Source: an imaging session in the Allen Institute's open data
# Two tiers of VIP cells: the upper bursts with picture and gaze, the lower ramps with running

About half an hour into this recording, a mouse has been watching the same picture flash more than forty times. The VIP interneurons just under the surface of its primary visual cortex are nearly quiet. Then its eye jumps to one side. The picture stays the same, yet the cells surge together and climb higher with each flash. They subside when the eye moves partway back, and surge again when it returns four seconds later.

VIP cells lying only 150 to 200 µm deeper spend the hour differently. Many climb during each grey gap and are cut off by the next picture, a rhythm that all but stops when the mouse stands still. VIP cells are often treated as one population broadcasting arousal or surprise. In this mouse their activity depended on depth, on the patch of cortex, and on the picture at which the eye was pointed.

## The cells and the task

VIP cells are inhibitory neurons named for the vasoactive intestinal peptide they make. Other work has shown that they inhibit somatostatin cells, which inhibit pyramidal cells, so VIP activity can release the local circuit from inhibition. Somatostatin cells inhibit VIP cells in return. In visual cortex, VIP cells favour running, small stimuli and low contrast, while high contrast suppresses them (Dipoppa et al., 2018, Neuron; Millman et al., 2020, eLife).

The mouse, a 130-day-old male, carried the calcium indicator GCaMP6f in its VIP cells. Seven planes were imaged together about 11 times a second, in primary visual cortex (V1) and the neighbouring lateral area (LM). Of 117 detected profiles, 24 were set aside as likely optical ghosts or dendrites of cells in another plane. That leaves 42 upper cells, 75 to 154 µm deep (14 in V1, 28 in LM), and 51 lower cells, 223 to 300 µm deep (25 in V1, 26 in LM). Activity is given in SD, units of each cell's own standard deviation during the task, and timings are good to about a tenth of a second.

For an hour, one of eight natural pictures, numbered 1 to 8 here, flashed for 250 ms every 750 ms. Licking when the picture changed earned water. On 186 occasions a flash was left out. Five minutes of grey screen came before and after the task, and a short film ended the session.

This was only the mouse's second session with these pictures. It caught 121 of 134 changes, but it also guessed, licking at 14 of 21 sham changes and at a third of unchanged pictures once three seconds had passed since its last lick. It almost never licked at an omission, but often licked at the picture that followed (42 of 55 occasions after such a wait). It ran for 90% of the task.

## Upper cells burst as a group

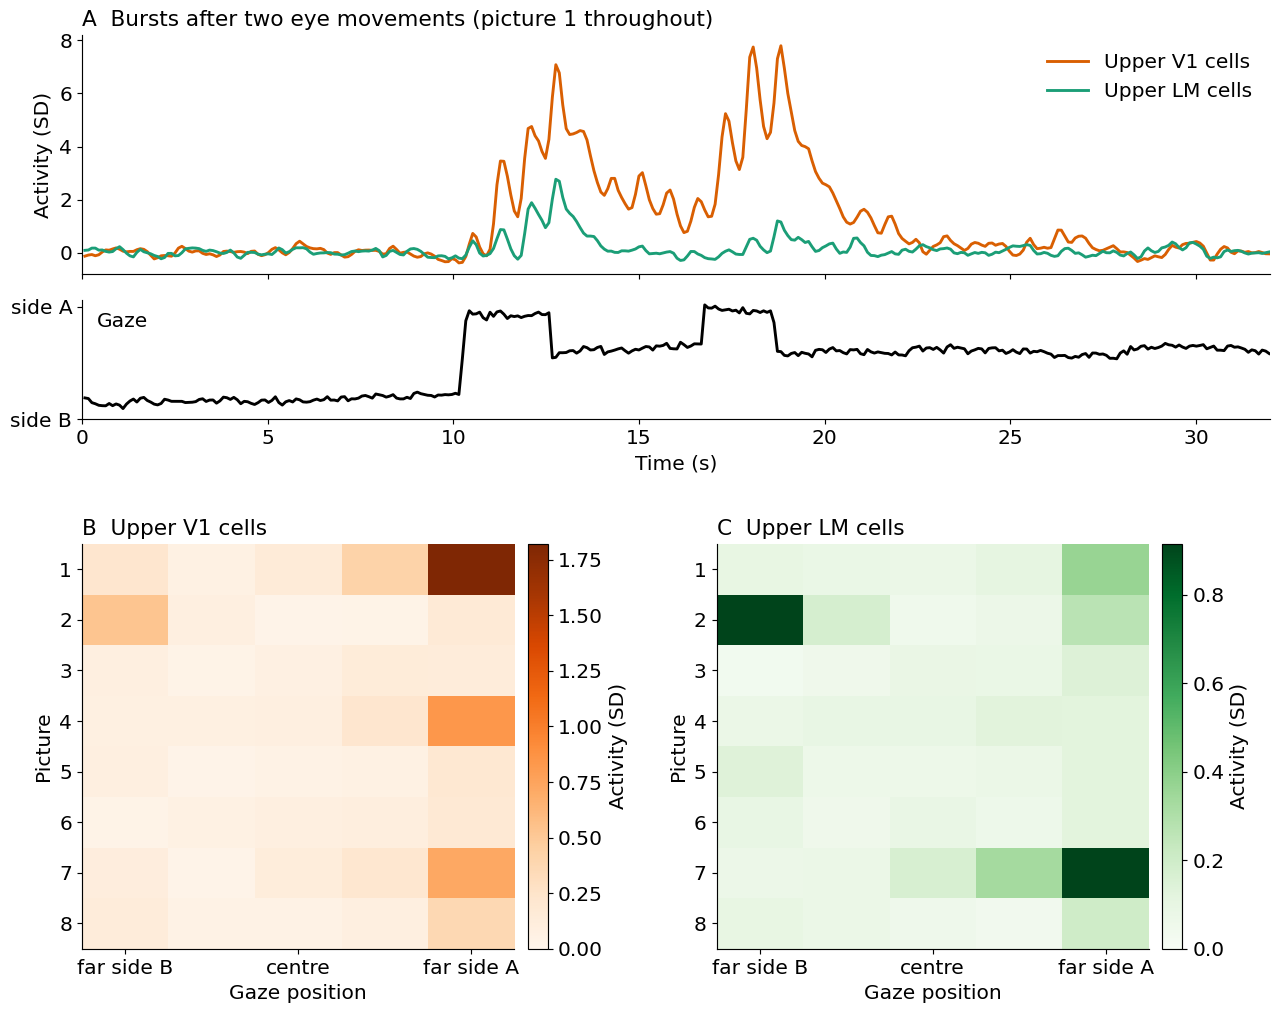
The upper V1 cells produced 42 bursts during the task, meaning episodes in which at least half of them were strongly active at once. That peak usually lasted under a second, but a quarter or more stayed active for a median of 2.9 seconds, and up to 12, filling 4% of the hour. When the cells' records were shifted against one another in time, no burst ever appeared. The upper LM cells produced 19, and the lower cells of either area fewer than five.

The task's designed surprises explained a minority of these events. Eleven of the 42 V1 bursts peaked just after a change or an omission, about three times the chance number.

The V1 bursts were strongest in the upper cells, which averaged 1.7 SD, but were not confined to them. Lower V1 and upper LM cells rose with them, from about 0.1 to 0.6 SD. Thirteen of the 42 recruited half of the upper LM cells, accounting for most LM bursts. Pairs of upper V1 cells had a mean correlation of 0.28, against 0.16 within upper LM, 0.11 between those two groups, and 0.13 among the lower cells of either area.

Bursts did not require pictures. Upper V1 produced 14 in the ten minutes of grey screen, four of them in the first minute of imaging. The largest came in the very first second and involved both tiers, perhaps a startle as the microscope started.

A plausible reading is that neighbouring upper cells share an input and sit near a common threshold. Mutual inhibition with somatostatin cells could supply that threshold, because VIP cells that begin to win also silence the cells that restrain them. Somatostatin cells were not recorded, so this is a guess.

## Picture and gaze together recruit the upper cells

Of the 42 V1 bursts, 25 began while the eye was in the outer fifth of its horizontal positions, where chance predicts about nine. The two extremes, each a tenth of the flashes, are called side A and side B.

The effect of gaze depended on the picture. With picture 1 on the screen, upper V1 cells averaged 0.19 SD at ordinary eye positions and 1.82 SD with the eye at side A, a nearly tenfold rise. All 14 cells took part. The same eye position gave an average of only 0.37 SD with the other pictures.

Upper LM cells favoured other combinations. Picture 7 raised them from 0.19 to 0.91 SD when the eye was at side A. Picture 2 raised them from 0.06 to 0.92 SD when it was at the opposite side, although that result rests on only 14 flashes. These two pairings also raised upper V1, to about 0.7 and 0.5 SD. In these states the cells pulsed with each flash, which suggests that the picture was driving them.

Gaze drifted over the hour and shifted with running, but neither accounts for the pattern. Within single unbroken runs of one picture, side A gave more activity in seven of seven runs of picture 1 in V1, and in eight of eight runs of picture 7 in LM, though two runs supplied most of the LM rise. The rise in the cell bodies was roughly 20 to 40 times that in the surrounding tissue.

The combination also predicted held-out stretches of the task. The separate effects of running, pupil, licking, brain motion, elapsed time, picture and gaze explained 17% of the flash-to-flash variance in upper V1 and 11% in upper LM. Letting the effect of gaze differ between pictures raised these to 23% and 18%, beyond all 200 time-shifted controls. It added two points at most for the lower cells, which followed the same pairings more weakly. Picture 1 at side A raised lower V1 from 0.13 to about 0.5 SD.

Much remains unexplained, and not every pairing held up. An apparent effect for picture 4 in V1 appeared in only four of eight runs. Arousal also contributed in V1, where picture 1 with a wide pupil reached 0.75 SD at ordinary gaze.

The probable mechanism is ordinary vision. Each patch of cortex looks at one part of the visual field, and an eye movement slides a different part of the picture into it. Given what is known of VIP cells, the effective part might be a region of low contrast. Neither the pictures nor the cells' receptive fields were available to test that. If it is right, some VIP activity that looks spontaneous is a visual response to a picture that has moved on the retina.

## The ramp between pictures is strongest in the lower cells

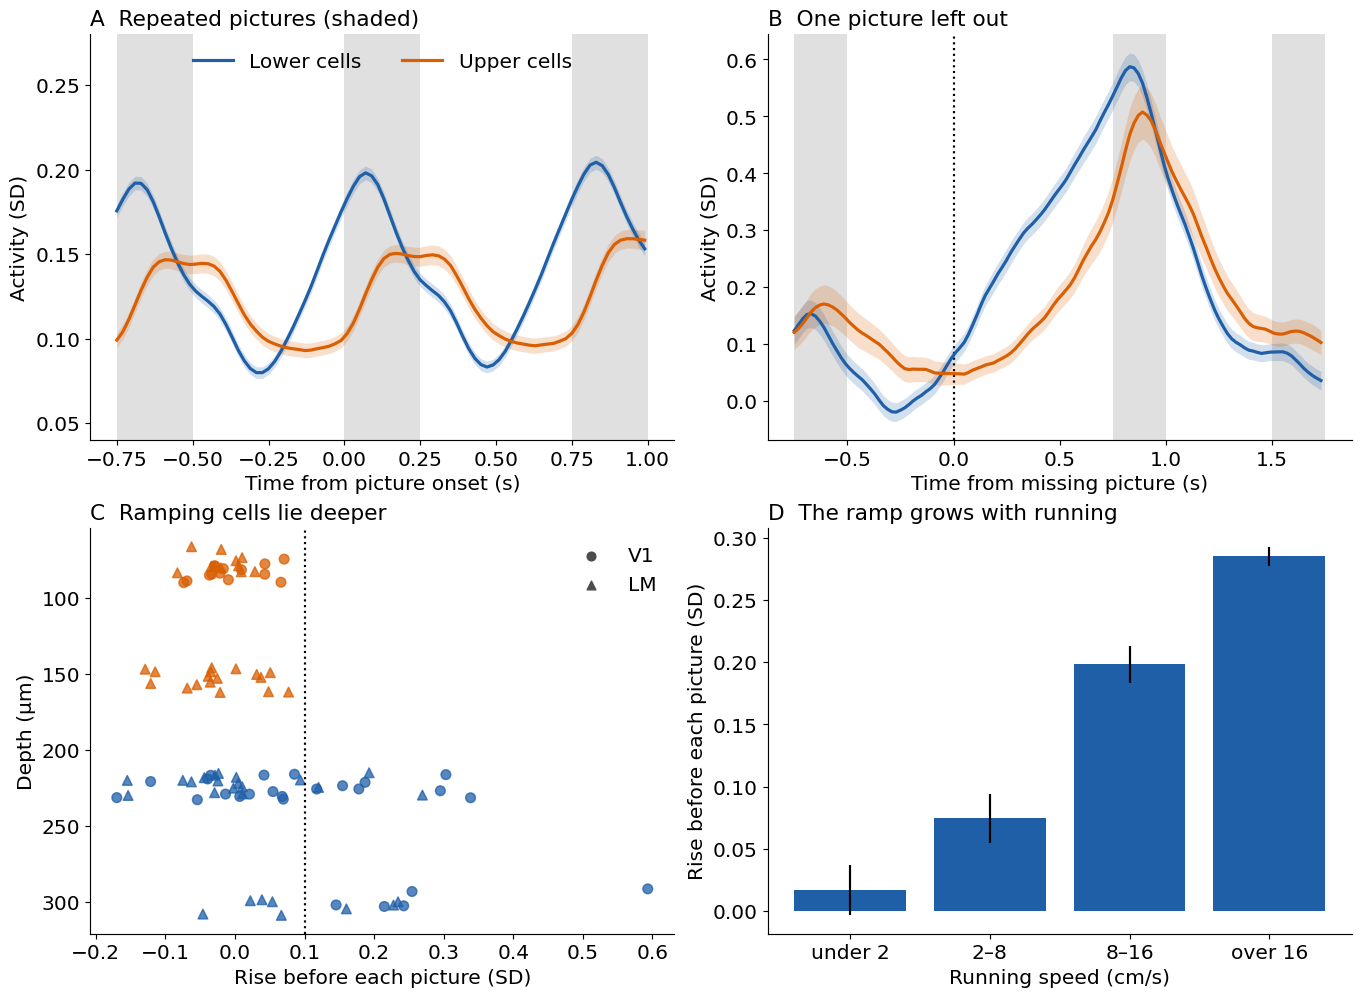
In this task, VIP cells are known to be driven by novel pictures. With familiar pictures they instead ramp up during the grey gaps, and ramp further when a picture is omitted (Garrett et al., 2020, eLife). On this second day, both patterns were present at once, and the ramp was sorted by depth.

A clear ramp, a rise of at least 0.1 SD in the third of a second before each picture, appeared in 18 of 51 lower cells and none of the 42 upper cells, about a fifth of which showed a smaller rise. Ramping cells made up 10 of 38 near 225 µm and 8 of 13 at 300 µm, so the tiers may be two ends of a gradient. They were found in both V1 (12) and LM (6). The division held in each half of the session and in uncorrected fluorescence. Poor visibility cannot explain it, since the upper cells gave the cleaner signals.

The lower population began to climb about 0.2 seconds after a picture vanished and peaked as the next appeared. The upper population stayed low through the end of the gap and rose modestly during the picture. Six cells in each tier were clearly driven by the repeated pictures.

Omissions showed that upper cells can ramp too, given time. A missing picture excited 65 of the 93 cells, including 41 lower and 24 upper cells. The lower population was halfway up 0.28 seconds after the picture was due (95% interval 0.20 to 0.34). The upper population got there at 0.57 seconds (0.49 to 0.61). The lag appeared in both areas.

A study pooling many mice found VIP responses slightly, but not significantly, stronger at depth (Najafi et al., 2025, iScience). Here the lower cells had risen by 0.50 SD when the pictures resumed, and the upper cells by 0.27. The upper cells reached a similar peak, 0.52 against 0.60 SD, only during the returning picture, which probably drove part of it.

The simplest explanation is that each picture suppresses these cells and that the lower ones escape sooner. An ordinary half-second gap is long enough for them, whereas upper cells need the longer gap of an omission. The lower cells' climb passed smoothly through the moment when the missing picture was due, as recovery would. Electrical recordings in this task show similar uninterrupted ramps (Nitzan and Buzsáki, 2025, Science Advances). A learned expectation could produce the same shape and is not excluded.

## The ramp depends on running

The 18 ramping cells rose by 0.28 SD before each picture when the mouse ran faster than 16 cm/s. The rise fell to 0.20 SD at 8 to 16 cm/s, to 0.07 SD at 2 to 8 cm/s, and to 0.02 SD when the mouse stood still. These values leave out the moments just after licking. The contrast was already present in roughly the first quarter of the task, so slow drift does not explain it.

Running seemed to matter more than pupil size. The ramp persisted during running with a small pupil (0.24 SD). It was small, roughly 0.1 SD, on the few dozen flashes when the mouse stood still with a normal or wide pupil.

The mouse braked slightly at each picture, so the ramp might merely have copied its speed. But the ramp kept its full size, 0.26 SD, on 295 flashes with almost no braking. Standing still also did not abolish the response to a longer gap. The 11 omissions that found the mouse nearly stationary raised these cells by 0.52 SD, against 0.73 SD during running.

Running probably supplies a steady excitation that the pictures repeatedly interrupt. With strong excitation, a cell would recover within the ordinary gap. With weak excitation, it would recover only when the gap is extended. The same idea could explain the two tiers, if the upper cells receive less of this drive.

## The cells distinguish pictures, even after a picture has gone

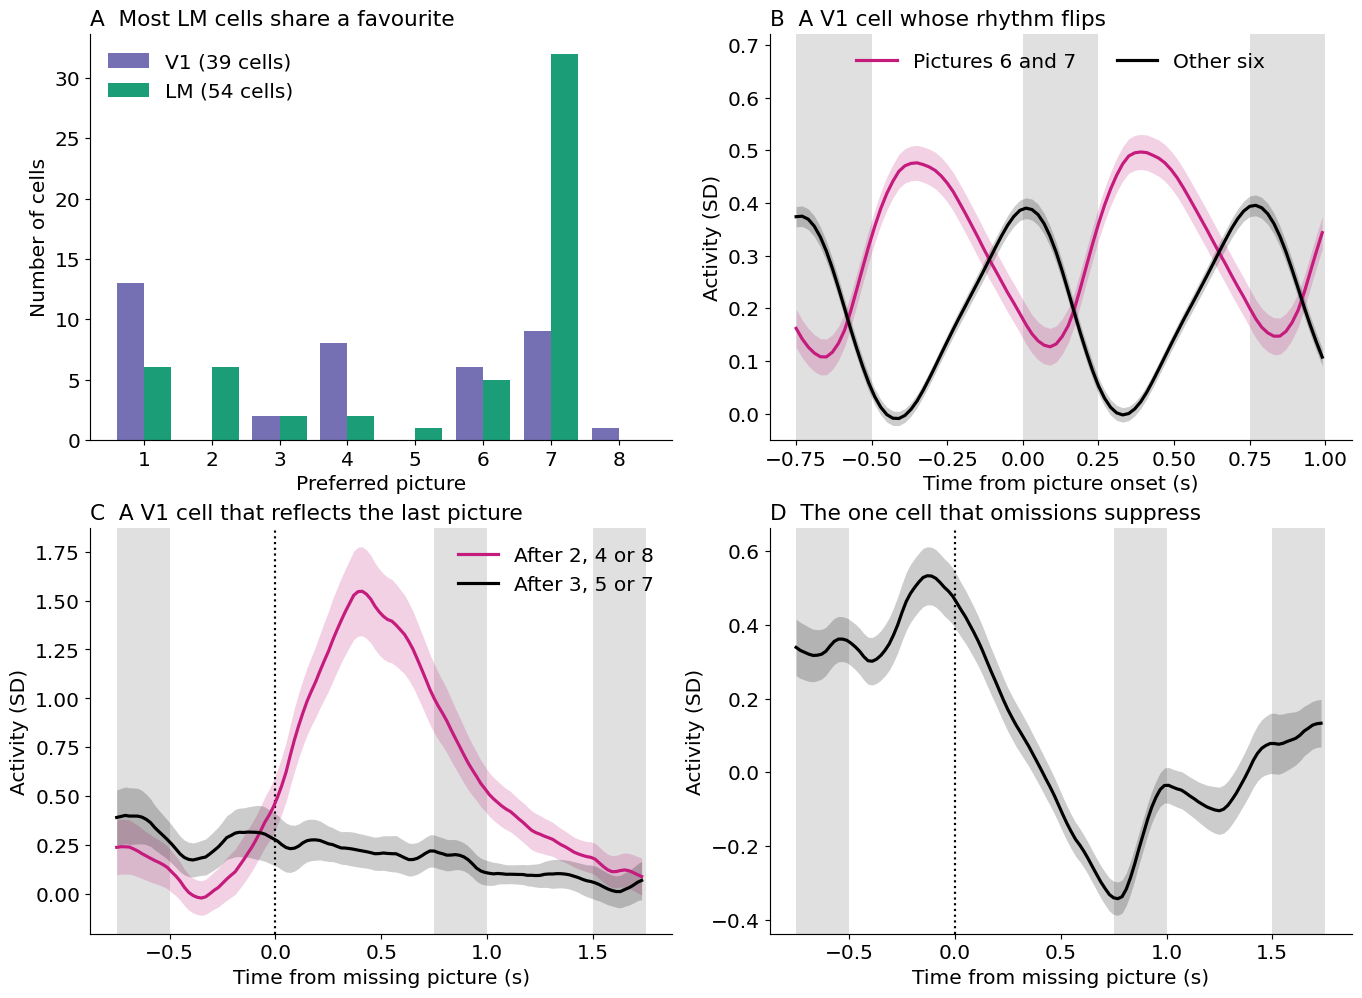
The activity of 56 of the 93 cells depended on which picture was repeating. In LM, the cells largely agreed: 32 of 54 were most active with picture 7, where an even split would give about seven. The LM population averaged 0.25 SD with that picture and 0.07 to 0.12 SD with the others. The preference survived when only running periods or only ordinary eye positions were counted. It strengthened over the hour, from 23 cells in the first half to 37 in the second.

V1 cells, recorded at the same moments, divided mainly among pictures 1, 4, 6 and 7. A picture that simply aroused the mouse should have won in both areas. The agreement within LM more likely reflects neighbouring VIP cells pooling the same local input.

The last picture also shaped the response to an omission. About a second after it had vanished, the pattern of rising activity identified it on 30% of held-out omissions. Chance is 12.5%, and shuffled labels never exceeded 20%. Accuracy was still 25% after allowing for lingering calcium, running, pupil and gaze.

One lower V1 cell showed this vividly. It reached 1.34 SD in omissions following pictures 2, 4 or 8, but only 0.21 SD after pictures 3, 5 or 7. The difference emerged only once the screen had been grey for about half a second, and it held in both halves of the session.

The VIP omission response to familiar pictures has been described as unspecific to the stimulus (Najafi et al., 2025). Here it was partly specific, though only eight cells showed this reliably on their own. That need not mean memory or prediction. Each picture could leave its own pattern of adaptation and inhibition, from which each cell rebounds differently.

## A change excites the cells, and reward is followed by a lull

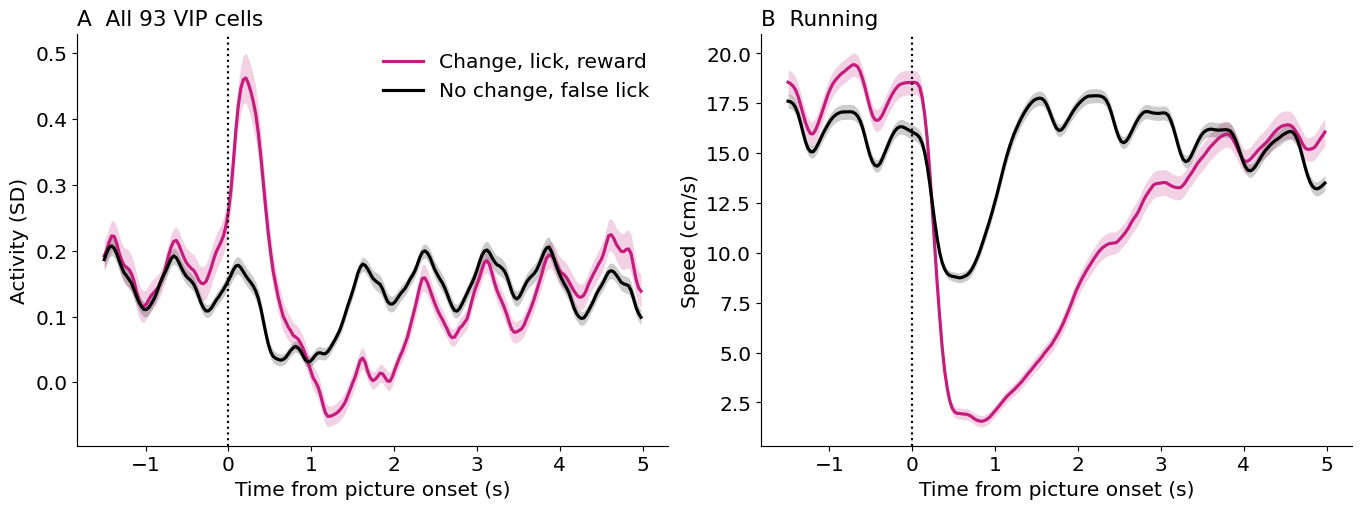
A change of picture clearly excited 39 of the 93 cells, in both tiers. The population peaked 0.22 seconds after the change, well before the typical lick at 0.50 seconds.

The mouse's guesses separate seeing from acting. Rewarded changes raised the population by 0.22 SD, whereas 437 false licks at unchanged pictures raised it by nothing. Even the false licks with equally hard braking gave only 0.05 SD. In neither area did the 13 missed changes differ detectably from the detected ones. Mean activity just before a picture did not predict a false lick.

The size of the LM response depended on the incoming picture, with no detectable effect of the outgoing one. Fresh visual input arriving through unadapted synapses could explain this.

Reward brought no second population peak. Instead, 62 cells fell below their earlier level and only two rose. The population dropped from 0.18 to 0.02 SD and took four to five seconds to recover. False licks, with their briefer braking, were followed by a shorter, shallower dip. Stopping to drink may explain part of the lull, but equally slow periods away from reward averaged 0.10 SD.

Reward activates VIP cells across the cortex during early learning of an auditory task (Szadai et al., 2022, eLife). The lull here may reflect a practised animal for which water is no surprise. Drinking, brain movement and the first repeats of the new picture all coincide with it, so its cause remains open.

## Two odd cells, and almost no silent ones

One V1 cell at 225 µm reversed its rhythm with the picture. For six pictures it was a typical ramping cell, peaking as each flash arrived. For pictures 6 and 7 it peaked about 0.4 seconds later, half a cycle away. Ramping and being driven can thus be two states of one cell, probably set by whether a picture brings it more inhibition or more excitation.

Another cell in that plane was the only one that omissions clearly suppressed. It peaked late in each ordinary gap. When the picture failed to come, it fell about 0.7 SD further than usual, reaching its minimum just as the pictures resumed. The fall was present in its uncorrected fluorescence and absent from the surrounding tissue. It may live on a brief rebound after each picture, or be inhibited by the VIP cells rising around it.

Hardly any cell ignored the screen. Only 30 clearly ramped or responded to repeated pictures, but 50 of the other 63 responded to changes or omissions. The film drove 71 cells repeatably, if weakly, including 46 of the 51 lower cells. Just one faint profile responded to nothing shown. Many apparently unresponsive VIP cells may simply have been held quiet by repetition.

## What this suggests

These results come from one mouse, with one field of view at each depth and no record of the cells that VIP cells inhibit. If they generalise, VIP cells could release the cortex from inhibition on two schedules, beyond their shared responses to changes and omissions. About a third of the lower cells would do so rhythmically in a running animal, just as each picture is due. Upper cells, especially in V1, would do so rarely and strongly, often when a particular picture meets a particular direction of gaze.

